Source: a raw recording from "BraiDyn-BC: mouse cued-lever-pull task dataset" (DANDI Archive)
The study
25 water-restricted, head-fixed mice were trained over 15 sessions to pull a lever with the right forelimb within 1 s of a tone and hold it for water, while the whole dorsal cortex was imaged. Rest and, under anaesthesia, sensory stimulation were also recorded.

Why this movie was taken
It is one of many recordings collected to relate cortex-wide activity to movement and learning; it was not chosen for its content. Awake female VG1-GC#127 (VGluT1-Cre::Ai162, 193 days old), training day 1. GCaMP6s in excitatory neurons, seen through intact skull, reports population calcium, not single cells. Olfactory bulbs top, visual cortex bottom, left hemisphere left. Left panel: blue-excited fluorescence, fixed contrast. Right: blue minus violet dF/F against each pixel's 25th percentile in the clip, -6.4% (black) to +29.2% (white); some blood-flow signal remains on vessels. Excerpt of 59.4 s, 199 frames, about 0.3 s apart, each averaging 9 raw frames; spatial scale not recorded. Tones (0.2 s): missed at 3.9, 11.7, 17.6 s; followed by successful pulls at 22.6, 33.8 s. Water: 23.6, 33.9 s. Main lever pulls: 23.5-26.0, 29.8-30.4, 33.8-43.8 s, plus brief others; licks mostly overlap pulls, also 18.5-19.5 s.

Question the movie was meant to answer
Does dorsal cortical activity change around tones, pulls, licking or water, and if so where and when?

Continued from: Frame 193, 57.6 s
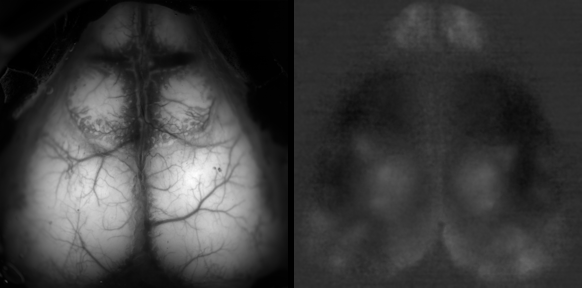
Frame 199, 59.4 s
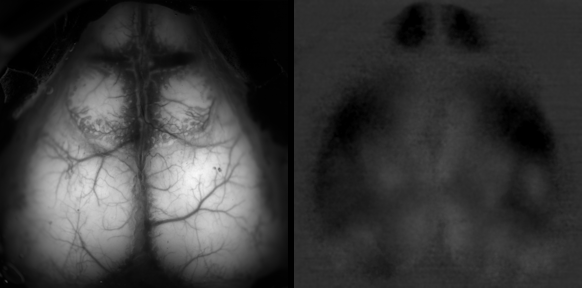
The cortex sinks into one of its deepest bilateral troughs about 2 s after the 56.4 s surge and its brief pull, then recovers from the midline outward. Frontal and lateral sensorimotor cortex fall to 4-6% below baseline by 58.2-58.5 s, partly past the display floor. The medial somatosensory pair fades too, the left focus lasting longest, while left lateral visual cortex flickers at 58.2-58.8 s. Inhibition or reduced firing after the burst could contribute, but the delay also fits a blood-volume rise, which in mice usually peaks 1-2 s after activity, left undercorrected here. The load sensor reads almost no body movement at 58-60 s, so a real drop in movement-related drive is also likely.

From 58.8 s medial frontal cortex returns to near baseline, paired midline strips, probably retrosplenial, strengthen, and the right lateral focus, probably whisker territory, reappears. Anterolateral cortex stays low, deepest on the right. Such strips preceded earlier surges, but the clip ends before this can be tested.

The olfactory bulbs fall from modestly raised to well below baseline as cortex recovers, perhaps as sniffing subsides. With no tone or water near it, this cycle reinforces that much large-scale activity follows the animal's own movements and its aftermath rather than the task cues.

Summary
Excitatory neurons across the dorsal cortex cycled between lulls and largely mirror-image activations, most of them around the mouse's own movements. Every recorded pull or lick bout from 5.3 s on, long or brief, came with a cortical rise. Brief bouts often opened in medial frontal and lateral, probably whisker, cortex (7.5, 45.6, 56.4 s); longer ones recruited anterolateral frontal and somatosensory cortex. A paired medial somatosensory focus, probably hindlimb or trunk, often outlasted the rest (21.0, 27.3, 31.5, 38.4-42.0, 47.1 s) and followed the body-movement sensor closely (r about 0.9 in 2 s bins). Visual cortex was partly independent: it peaked late at 6.3 s, led at 18.3 s, flared on the left at 11.7 s and dipped at 37.8, 40.2 and 52.8 s.

Around pulls, frontal cortex rose and faded while the somatosensory pair persisted, even as pulling and licking continued. One large burst, at 12.0 s, had no pull or lick, and a smaller medial flash at 51.0 s preceded licks. The midline sinus brightened with lick bouts (r about 0.85), so it is not cortical firing. Summed signals and imperfect blood correction still limit how much of each rise or fall can be called spiking.

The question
Yes for movement, but its parts cannot be separated. Dorsal cortex rose around all three main pulls (23.1-24.3, 29.4-30.3, 33.6-34.8 s) and around brief pulls, with or without water or a tone. Licking began 0.4-0.6 s before each main pull, so pull, licking and posture overlap. Licking without a pull (18.5-19.5 s) came with an equally broad surge. Widespread movement-related activity across dorsal cortex is known from another mouse task (PMC8324299).

Missed tones gave no consistent response: after 3.9 s the main rise came with a pull at 5.3 s, the 11.7 s tone coincided with a visual, then bilateral, burst, and visual cortex led after 17.6 s. Water cannot be separated from pulling and licking. The left forelimb zone led at 23.1-23.7 s (17% against 9%) and more weakly at 29.7 s, but not at 33.9 s or most brief pulls, so a right-forelimb signature is suggestive, not reliable. Three main pulls cannot show learning.

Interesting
First, abrupt surges at 7.5, 12.0 and 56.4 s appear in the blue-excited fluorescence itself, with image shifts under 0.2 pixel, so violet subtraction and motion explain little. Two came with brief pulls. The 12.0 s burst fell during stillness and resembles bursts every 1-2 s in this mouse at rest on day 7, so a quiet-state burst is likely (moderate confidence). Its collapse is faster than GCaMP6s decay alone. Epileptiform events in other GCaMP6 lines favour anterolateral cortex and are typically absent in visual cortex (PMC5604087), unlike this visual-led one, but only simultaneous electrical recording would settle it.

Second, the medial somatosensory pair tracked body movement more closely than any other region measured, and did so in three other recordings, one from another mouse (r about 0.75-0.9). Hindlimb or trunk feedback during bracing is likely; its identity needs sensory-stimulation maps from the same mouse, and its cause body video or paw-force measurement.

Third, the olfactory bulbs loosely followed cortex and movement after about 0.5 s (r about 0.5-0.6) but not always: high at 27.0 and 42.3 s, low at 30.0 s during a pull. Mitral and tufted cells may follow sniffing or arousal; nasal-pressure and pupil recordings, with vascular controls, would test it.

